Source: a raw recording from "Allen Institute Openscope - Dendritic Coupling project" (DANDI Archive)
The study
The authors use a dual-beam two-photon mesoscope to record two depths of visual cortex at once in awake, head-fixed mice free to run on a wheel. They ask whether coupling between apical dendrites and cell bodies depends on how well visual input matches predictions. Mice see Gabor-patch sequences and natural movies, with patterns violated in some sessions.

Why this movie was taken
It is one of many recordings in the collection, not chosen for what it shows. Male mouse 635489 (Cux2-CreERT2;Camk2a-tTA;Ai93, 159 days old), posteromedial visual area. GCaMP6f in layer 2/3 pyramidal neurons brightens as calcium rises with activity. Left: nominal depth 39 µm, aimed at apical dendrites (may include upper somata). Right: 181 µm, aimed at cell bodies. Bright cells can ghost at the same spot in the other panel. Blank screen 0 to 9.9 s; then regular sequences to 50.2 s (four 0.3 s Gabor images, 0.3 s blank, every 1.5 s), no violations. Recorded running speed is 0 throughout. Motion-corrected and denoised by the authors; 3 raw frames averaged per frame (about 0.31 s), so brief events are blurred. Fixed contrast, set separately per panel. Scale not recorded; orientation may be rotated or mirrored.

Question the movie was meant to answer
What activity appears at each depth during the blank screen and the regular sequences, and are the two depths related?

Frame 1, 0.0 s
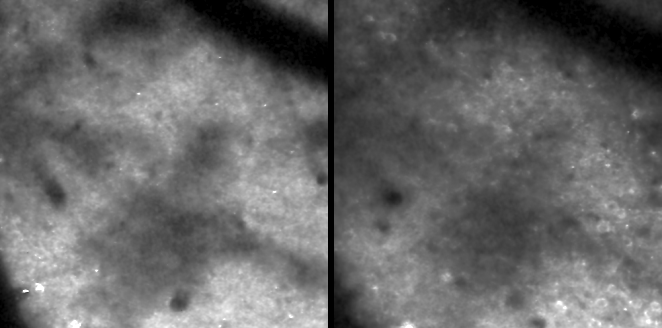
Layer 2/3 pyramidal neurons in a higher visual area are being sampled at two levels of the same column of cortex. Their apical dendrites branch in the shallow plane, where tightly packed thin processes merge into a diffuse GCaMP6f glow with a few bright specks, probably dendrite cross-sections or other small processes. In the deeper plane, some cell bodies appear as small rings because GCaMP6f fills the cytoplasm but is largely kept out of the nucleus. Blood vessels carry no indicator and absorb light, so the broad dark band crossing a corner at both depths is probably a large surface vessel and its shadow; similar shading may explain the dim central territory, rather than silent neurons.

Normally, feedforward input drives spikes that let calcium into the soma and can travel back into the dendrites, while feedback arriving in layer 1 can excite the tufts locally. The experiment asks how tightly these compartments follow each other, here first without patterned input and then with a predictable Gabor sequence.

At present the mouse is awake and still before a blank screen. Only scattered somata and puncta stand out, with no field-wide burst evident, but one frame cannot separate activity from resting calcium or strong indicator expression.

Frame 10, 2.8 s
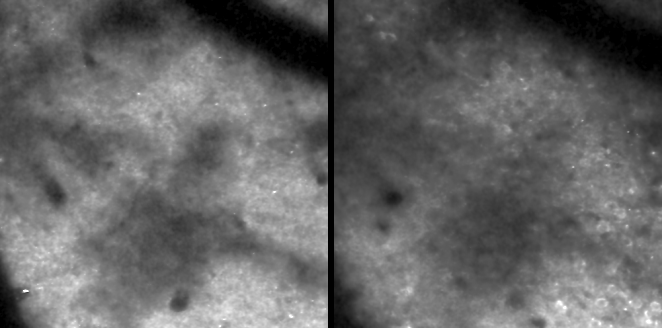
Without patterned input, individual neurons fire sparsely and at different times. In the shallow plane, compact structures near the dark edge opposite the large vessel lose most of their brightness by 0.6 s, so they were caught in calcium transients as the movie began. Their quick fall suits GCaMP6f after a brief bout of activity, while a neighbouring speck stays bright and more likely reflects resting signal or strong expression. Beside that speck the deep match is fainter, as an optical ghost would be. At the adjoining field edge the deep signal is about as strong as the shallow one, so a deep structure there may be active too.

The deep plane has its own events. A small structure on the side near the large vessel stays bright to 0.6 s, then dims by 0.9 s. A thin, beaded process then lights up from 1.3 s, peaks at 1.6 s and is gone by 2.5 s. It runs in two offset stretches from the field edge to a ring-shaped soma, and a short separate segment toward the far cell cluster brightens with it. It is probably a dendrite or axon lying within the plane, and it fires here with only a blank screen and no clear shallow partner. Most of the tissue stays steady at both depths.

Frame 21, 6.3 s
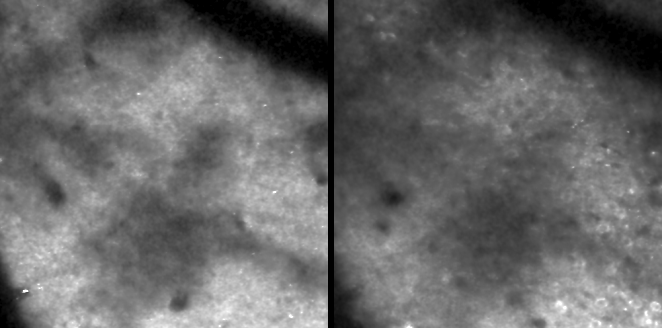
Spontaneous activity stays sparse under the blank screen, with single cells or processes active one at a time. In the deep plane, a compact structure at the lower edge of the cell cluster nearer the large vessel brightens at 4.4 s and has dimmed by 5.0 s. That pace fits a brief spike burst in a soma or thick proximal dendrite, followed by calcium clearance. No matching rise beyond a faint, ghost-like one is evident at the same place in the shallow plane, though a tilted apical dendrite could place its tuft elsewhere.

At 6.3 s, the structures that were active at the start rise again, weakly. In the shallow plane, small puncta beside the persistently bright speck become clearer. At the adjoining field edge both depths brighten at the same place, but the deep rise is about 1.7 times the shallow one. A ghost of the shallow structure should be weaker than its source, so a deep cell or thick dendrite is probably active there itself.

Elsewhere, the deep beads beside the ring-shaped somata and the shallow dendritic glow stay steady, including over the dim central territory, so there is no shared, field-wide event linking the depths.

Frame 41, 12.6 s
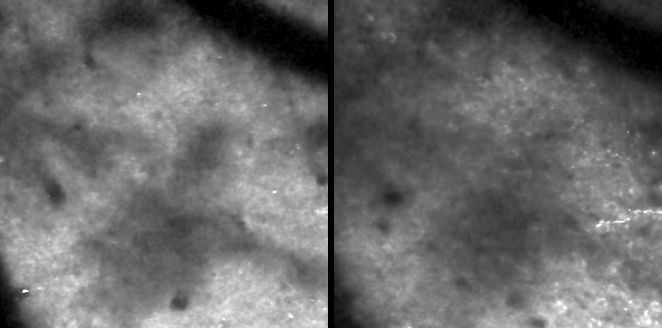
The visual sequence begins at 9.9 s, yet the population does not switch on together: activity stays sparse. Before it, at 7.3 s, a ring-shaped soma at the far edge of the deep cell cluster flares into a solid disk and fades to a ring again by 8.5 s, consistent with a spontaneous spike burst. A weaker, briefer signal at the same spot in the shallow plane is probably its ghost. A shallow punctum at the field edge opposite this cluster also brightens at 9.8 s, just before the images start, and a soma-sized deep structure between the dim central territory and the dark edge gives a small rise at 10.4 s.

By 12.3 to 12.6 s, the thin, beaded process that fired at 1.6 s shines again among the deep ring-shaped somata, running to the edge of the field in the same two offset stretches. It was barely visible at 11.7 s. Calcium probably entered along much of one dendrite or axon, through its own spikes or a local dendritic event. The faint shallow match at its outer end is ghost-like, not evidence of coupling. Because the same process fired under the blank screen, an event during the second sequence cannot establish a visual response. The shallow dendritic glow stays steady.

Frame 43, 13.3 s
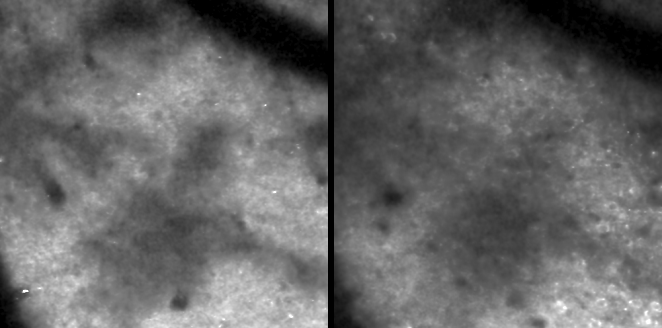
The active process in the deep plane is returning to rest, its calcium falling along its whole visible length at once. Both offset stretches lose most of their brightness by 12.9 s, and by 13.3 s only faint beads remain on the outer stretch. The neighbouring ring-shaped somata stay sharp and in place while it fades, as expected for a calcium transient in one neurite. The rapid fall fits GCaMP6f in a thin neurite, whose large membrane area for its volume probably lets pumps clear calcium quickly. A shorter row of beads nearer the large vessel dims too; whether it belongs to the same neuron is unclear.

The shallow signal at the matching edge disappears in step, as a ghost would, while the surrounding dendritic glow holds steady. The third sequence starts at about 12.9 s, but neither depth shows a population-wide rise by 13.3 s.

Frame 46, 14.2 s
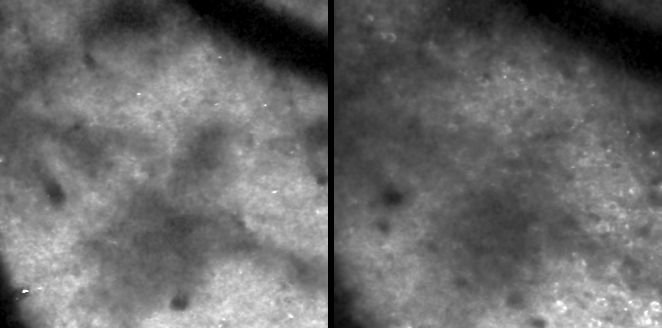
One layer 2/3 neuron in the deep plane becomes active again during the third sequence. In the cell cluster farthest from the large vessel, the soma near the corner of the field that flared under the blank screen at 7.3 s brightens into a clear ring by 13.6 s, peaks at 13.9 s and is already fading at 14.2 s. GCaMP6f in the cytoplasm around a dimmer nucleus makes that ring, so calcium is probably rising in the cell body after a spike burst, weaker than the earlier one, which filled the whole disk. The transient lasts under a second, much like that of the thin process. Its neighbours change little, so the Gabor images have not recruited the cluster together. A cell that fires both with and without images cannot be called visually driven from one rise.

No comparable rise appears at the same place in the shallow plane, and the dendritic glow remains steady there. This neuron's tuft may lie elsewhere or stay too dim to resolve, so missing coupling cannot be inferred. The earlier active process remains near baseline.

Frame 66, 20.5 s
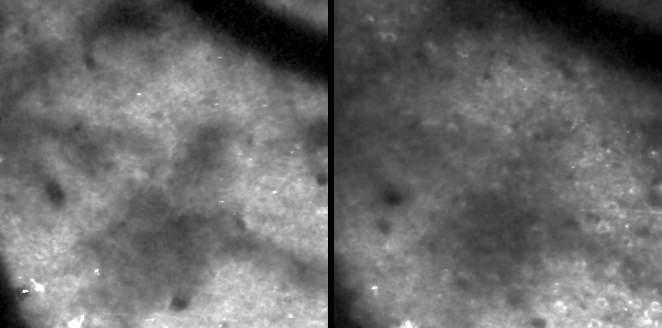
Activity moves between several cells and processes that have already fired. In the shallow plane, the compact structures near the dark edge opposite the large vessel flare partly at 14.8 s and fully at 20.5 s. Some were active under the blank screen, so visual input is not required. Their synchrony suggests branches of one neuron or shared input. The inner deep match is probably mainly a ghost. At the field edge, however, the deep patch is as bright as the shallow one, more than the tenth to a quarter typical of isolated ghosts here, so both depths may hold an active structure at that spot.

In the deep plane, a soma-sized structure between the dim central territory and the dark edge fires at 18.0 s. The thin process fires at 18.3 s, about as strongly as before, from the field edge to a bright end touching a ring-shaped soma, and the short segment that joined it at 1.6 s joins again. This repeated path supports one recurrently active neurite, but contact with that soma does not prove it belongs to that cell.

At 19.9 s curved shallow branches nearer the large vessel light briefly, and several deep cells fire, including the soma near the corner that was active at 13.9 s. None repeats in every sequence, so drive by the images is unreliable at best.

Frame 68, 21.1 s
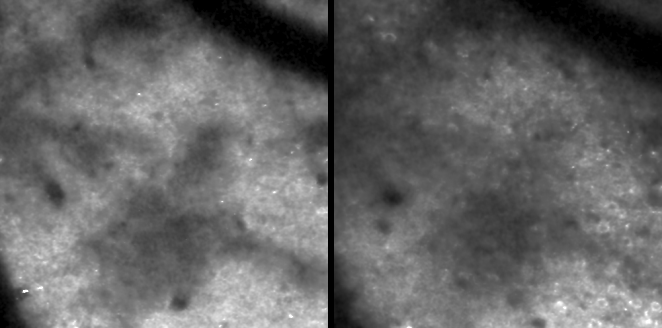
The flare in the shallow plane is a single brief calcium transient that several structures share. Near the dark edge opposite the large vessel, the biggest one shrinks from a branched patch to a short bar by 21.1 s. The patch at the adjoining field edge and a small pair of puncta farther in fade over the same 0.6 s. This synchronous decline strengthens the case for branches of one neuron or common input, with pumps and buffers clearing calcium once firing or local dendritic excitation stops. The nearby speck stays bright, as it did earlier, so it is probably resting signal or strong expression.

The deep spots at matching positions fade in step. That fits a ghost for the inner spot; at the field edge the deep patch was too bright to be only that, so linked activity at both depths remains possible. The eighth sequence, begun at about 20.4 s, is still running, so these structures are not held active throughout it. Elsewhere, one small shallow punctum on the side near the large vessel brightens by 21.1 s, probably a separate neurite; the deep somata barely change.

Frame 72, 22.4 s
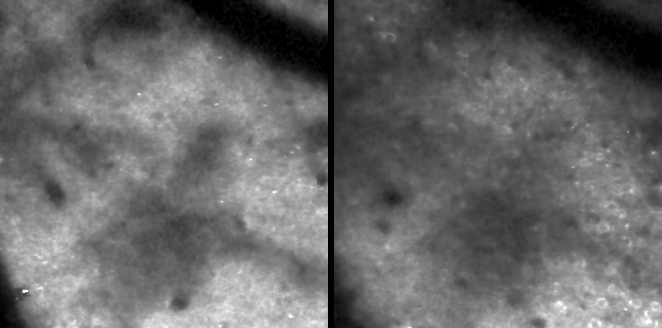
The shallow structures that flared together are back at rest. Beside the dark edge opposite the large vessel, the short bar reaches its pre-flare brightness by about 21.5 s and then stays level to 22.4 s. Calcium was thus cleared within about a second of the peak, with no measurable slow tail, as expected for GCaMP6f in small dendrites once firing or local excitation stops. The adjacent speck holds its brightness throughout, which strengthens the view that it reports resting signal or strong expression rather than the same transient.

A shallow structure at the field edge on the side nearer the large vessel peaks on its own at 21.5 s and fades by 22.4 s, probably a separate neurite.

The ninth sequence begins at about 21.9 s, but it neither rekindles the group nor brings a population-wide rise at either depth by 22.4 s. In the deep plane, the ring-shaped somata show only modest fluctuations, and the recurrent thin process stays near baseline. The cell bodies supplying these branches may lie outside the imaged plane or field.

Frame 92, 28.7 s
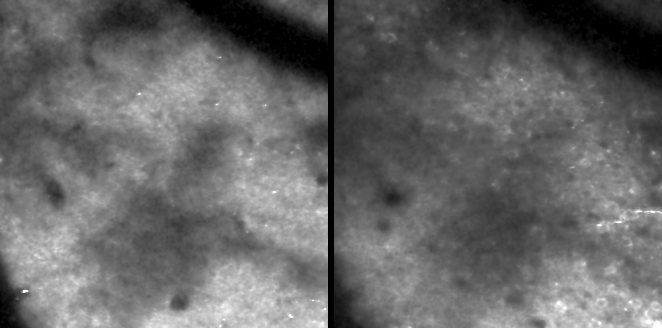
Separate bursts of activity occur here, first in the shallow plane and then in the deep plane. A small shallow structure beside the persistently bright speck fires at 24.0 s. On the side nearer the large vessel, a thin process fills with calcium from 24.6 s and peaks at 24.9 s. By 25.6 s the curved branches that fired at 19.9 s have joined it, and nearly all have faded by 26.5 s. The branches fired without the process at 19.9 s, so they need not belong to one neuron; neighbouring neurites sharing an input would also explain the stagger.

The recurrent deep process then fires a fourth clear time, rising at 28.1 s and peaking at 28.4 s. A soma at the very corner of the far cluster brightens with it and peaks at 28.7 s. It did not fire in the earlier process events, so this is probably chance or shared input. The faint shallow signals at matching places are ghost-like. The shallow burst followed a different path and had decayed about two seconds earlier, so it is no sign of coupling between depths.

All this falls within regular sequences, but most repeats lack it, and the dendritic glow stays steady. Sparse, unreliable visual drive or spontaneous firing could explain it.

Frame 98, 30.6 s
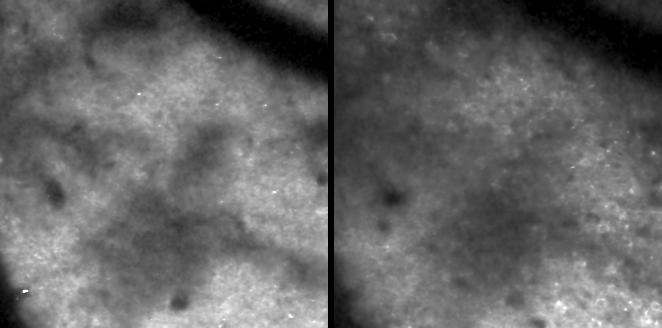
The recurrent deep process ends this event with the same rapid calcium fall along both stretches: most brightness is lost by 29.0 s, leaving only a faint outer trace. The corner soma that fired with it also falls back, reaching baseline by about 29.7 s.

A different deep cell then becomes active. At the near edge of the cluster farthest from the large vessel, a compact structure brightens at 29.7 s, peaks at 30.0 s and has largely returned to baseline by 30.3 s. It is probably a soma cut above or below its nucleus, since it fills rather than forming a ring, although a thick proximal dendrite is possible. The short transient fits GCaMP6f after a short burst; single spikes were detected only about 40% of the time in somata of this mouse line (PMC8060029). Neighbouring rings stay steady, so movement is an unlikely cause.

This event follows the start of a sequence at about 29.4 s, which permits a visual response, but one occurrence cannot distinguish that from spontaneous firing. The shallow plane shows a rise of about a quarter of the strength at the same spot, as a ghost would; its tuft may lie elsewhere.

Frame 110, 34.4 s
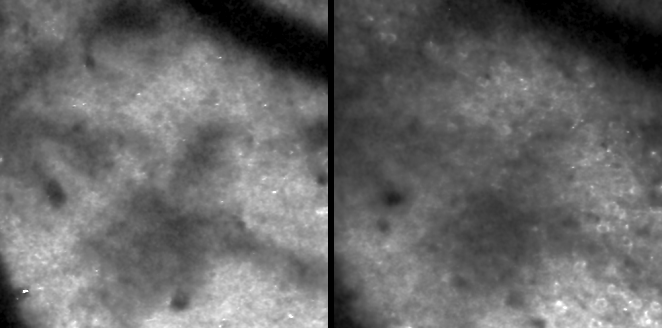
Activity stays brief and local at both depths. In the deep plane, the soma-sized structure between the dim central territory and the dark edge opposite the large vessel fires again. It is already bright at 31.6 s, peaks at 31.9 s and is back near baseline by 32.5 s. It fired at 18.0 s and weakly at 10.4 s, so at least some of this dimmer tissue holds a recurrently active cell, probably a soma. It skips most sequences between these events, so the images do not drive it reliably. No shallow partner is evident beyond a ghost-like trace.

About two seconds later, several separated shallow puncta brighten. A pair in the half of the plane farther from the large vessel and a small streak near the field edge stand out by 33.8 s. The streak lies where a branch fired at 19.9 and 25.6 s; it is gone by 34.4 s while the pair persists. They are probably short dendritic segments, active by local input or back-propagating spikes. The delay and different positions give no evidence of coupling, and successive sequences still evoke no population-wide rise.

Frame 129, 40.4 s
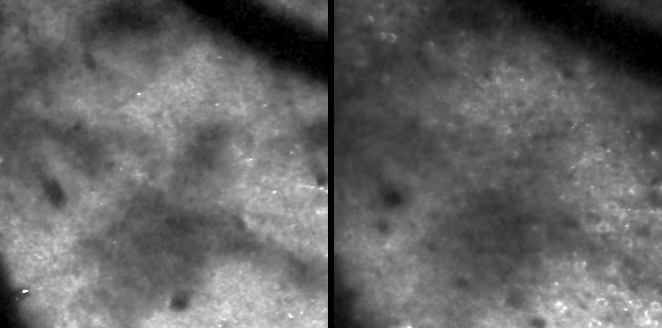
Shallow dendrites are active in successive local bursts, and two spots give the best hints so far of linked depths. Structures beside the dark edge opposite the large vessel flare together again from 34.7 s, peak at 35.0 s and largely fade by 36.3 s. At the field edge the deep patch is at least as bright as the shallow one. It rises again at 37.9 s and stays up to 39.4 s after the shallow structure has quietened, so it is not merely a ghost.

Nearer the large vessel, an isolated shallow edge structure fires at 36.3 s. A thin process then peaks at 37.9 and 38.8 s, falls to a third by 39.8 s and rebounds at 40.4 s, as repeated firing would. Curved segments nearby join it at 38.2 to 38.5 s and are gone by 39.4 s. With them, a short oblique shallow segment and a round deep spot at the same place brighten together. The deep spot is comparably strong at 38.2 s and fades faster, as an ascending dendrite cut across beneath its branch might, although ghosting may contribute.

The deep process gives only weak rises at 35.0 and 37.6 s. The recurrent deep cell near the dark edge fires at 36.0 s, and a compact structure in the cluster nearer the large vessel at 38.5 s. No event is locked to each sequence.

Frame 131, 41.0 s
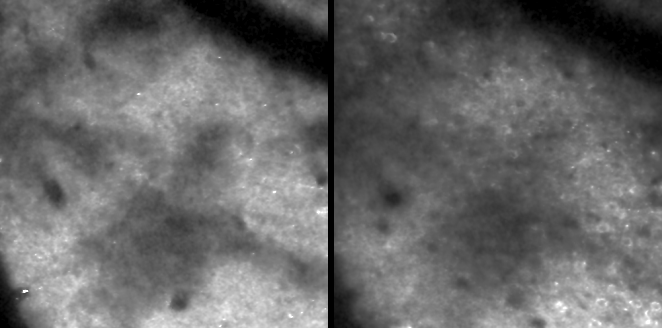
The shallow process on the side nearer the large vessel is returning to rest after its last rebound. Its calcium falls along the whole visible length between 40.4 and 41.0 s, leaving a faint trace. This quick fall, after several separate peaks, suggests that repeated firing or repeated local dendritic input kept calcium high, rather than one slowly decaying transient. The decline begins while the Gabor images are still showing, so this sequence does not sustain it.

At the adjoining edge of the shallow plane, a small structure looks brighter by 41.0 s, perhaps a separate neurite becoming active.

In the deep plane, a thin process on what appears to be the recurrent path also dims, though it was only weakly raised, which makes the brightening shallow structure unlikely to be its ghost. The two fading processes lie in different places, so they could share input or a parent neuron, but the deep process fired strongly at 28.4 s without this shallow partner, and the shallow one fired at 24.9 s without the deep. The ring-shaped somata remain steady.

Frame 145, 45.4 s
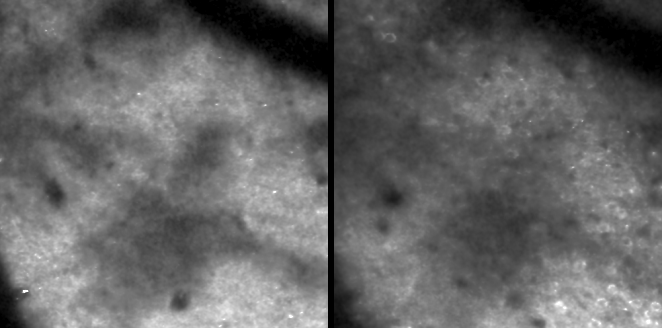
Three neurons, or parts of neurons, in the deep plane become active one after another, each briefly. A compact structure on the dim side of the cluster nearer the large vessel is bright at 42.6 s and back near baseline by 43.2 s. Another, in the territory toward the opposite dark edge but at a different spot from the recurrent cell there, brightens at 43.9 s and fades by 44.8 s. Both are probably somata or thick dendrites after short spike bursts.

At 44.8 s a ring-shaped soma in the farthest cluster becomes a solid disk, stays so at 45.1 s, then is a ring again by 45.4 s. The same change accompanied the 7.3 s burst of another soma in this cluster. A shallow signal about a quarter as strong appears at the same spot in both frames, as a ghost of a real bright cell would. Intense firing, with glare over the nucleus, is therefore more likely than an artefact, although the rise and fall are unusually abrupt.

These events fall at different phases of successive sequences, so they show no shared visual locking. The shallow edge structure had dimmed by 41.7 s, and no shallow partner beyond ghost strength accompanies the deep events.

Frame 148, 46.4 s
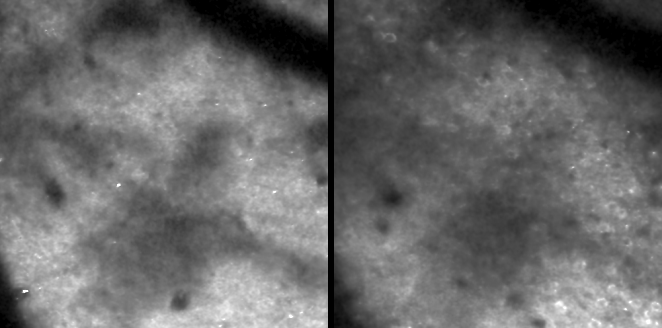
A small shallow dendritic segment becomes active alone while the surrounding tuft tissue stays quiet. A compact punctum in the half of the shallow plane farther from the large vessel, just outside the dim central territory, is inconspicuous through 45.8 s, stands out at 46.1 s and is brighter still at 46.4 s. Calcium has probably entered a short stretch of dendrite, through local synaptic excitation or a back-propagating spike; an axonal bouton is also possible. The glow around it shifts by only a few percent, so this is not part of a wider tuft event.

The rise follows a sequence start at about 45.9 s, which permits a visual response to the first image, but one coincidence cannot establish it.

In the deep plane, a short row of beads beside the cluster nearer the vessel dims slightly after 45.4 s, perhaps calcium clearing from a neurite. At most a faint, ghost-strength signal accompanies the shallow punctum there, and the soma that filled at 44.8 s does not flare again, so nothing here links the depths.

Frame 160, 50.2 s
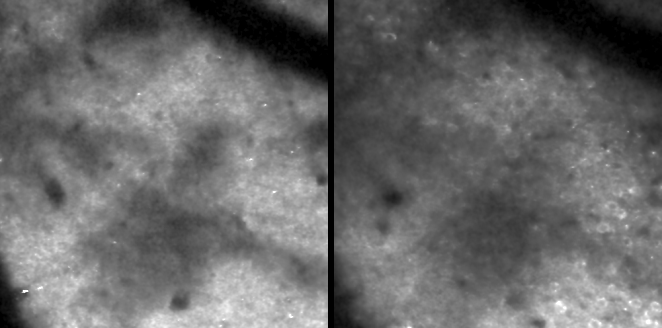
Two deep-plane cells fire in turn as the last sequences run. On the dim side of the cluster nearer the large vessel, the compact structure active at 42.6 s flares again at 47.0 s and is near baseline by 47.7 s. At 48.3 s a rounded structure near the isolated ring-shaped soma, outside both main clusters, brightens and dims by 48.9 s. Both are probably somata after short spike bursts, with GCaMP6f fading as calcium clears. Each fires late in a sequence, but neither visibly repeats in the next one, so consistent visual drive is not shown.

Neither has a shallow counterpart, although their tufts may lie elsewhere. The shallow punctum that peaked at 46.4 s is still bright at 47.0 s and declines to a weak residue by about 47.7 s, slower than most transients here. Beside the dark edge opposite the vessel, a short segment of the repeatedly active shallow group is modestly brighter again by 50.2 s, and the deep patch at the field edge rises with it.

Across the movie, sparse, local activity occurred at both depths with or without patterned input. Most same-place pairs look like ghosts. That field-edge spot and the paired segment at 38.2 s are candidates for linked depths, but cell identity is uncertain and coupling is not established.

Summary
Layer 2/3 pyramidal neurons let calcium in when they spike or when their dendrites are excited locally. GCaMP6f then brightens and decays as calcium is cleared. In this still mouse, activity stayed sparse and local.

During the blank screen, compact shallow structures were bright at 0.0 s and dim by 0.6 s. A beaded deep process fired at 1.6 s, a compact deep structure at 4.4 s and a ring-shaped soma at 7.3 s. Once sequences began, many of the same elements fired again. The process fired at 12.6, 18.3 and 28.4 s, with weaker rises at 35.0 and 37.6 s. The soma fired at 13.9 and 19.9 s, and another deep cell at 18.0, 31.9 and 36.0 s. The shallow group flared at 14.8 s (partly), 20.5 and 35.0 s. Curved shallow branches fired at 19.9, 25.6 and 38.5 s, twice beside a thin process active at 24.9 and from 37.6 to 40.4 s. Typical dendritic glow stayed within about 2%, and no population-wide response appeared.

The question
The movie answers the first part fairly clearly and the second only partly. Both depths show brief, scattered events with the screen blank and during sequences, at about 0.6 to 0.7 detected events per second before and 0.8 to 1.0 after. Ten seconds of blank is too short to call that a change. No response recurs with each sequence. Deep events peak somewhat more often late in a sequence, but this pattern was noticed afterwards in few events and is only a hint. Single spikes would often be missed: in this mouse line, they were detected in somata about 40% of the time (PMC8060029).

Most same-place pairs have a partner of about a quarter strength or less, as ghosts would. Two do not. At the field edge beside the shallow group, the deep signal matches or exceeds the shallow one, and at 38 to 39 s it outlasts it. At 38.2 s, a shallow segment and a round deep spot brighten comparably, then fade differently. Both could be parts of one neuron, but display saturation, denoising and possible ghosting leave coupling unproven. In layer 5 of mouse visual cortex, most tuft events were also seen in the soma, while about 40% of somatic events faded before the tuft (PMC6974354), so unpaired deep events would not exclude coupling here.

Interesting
1. One deep neurite fires repeatedly (1.6, 12.6, 18.3, 28.4 s), first under the blank screen. It needs no images, though images might still modulate it. I am confident the path recurs; whether it is dendrite or axon is open. Averaging many trials and tracing it in a volume stack would test this.

2. Separated shallow structures flare together at 20.5 and 35.0 s, and some were active at 0.0 s. They may be one neuron's branches or share input. Synchrony is clear, common identity uncertain. The deep patch at the field edge makes this the best place to look for a soma or apical trunk: imaging the planes one at a time would remove ghosting, and reconstruction could trace the cell.

3. A shallow process peaks at 37.9, 38.8 and 40.4 s, then falls by 41.0 s. Repeated spikes or repeated dendritic input could explain it; my confidence in either is low. Faster imaging with simultaneous recording from its traced soma, then blocking NMDA receptors locally, would help.

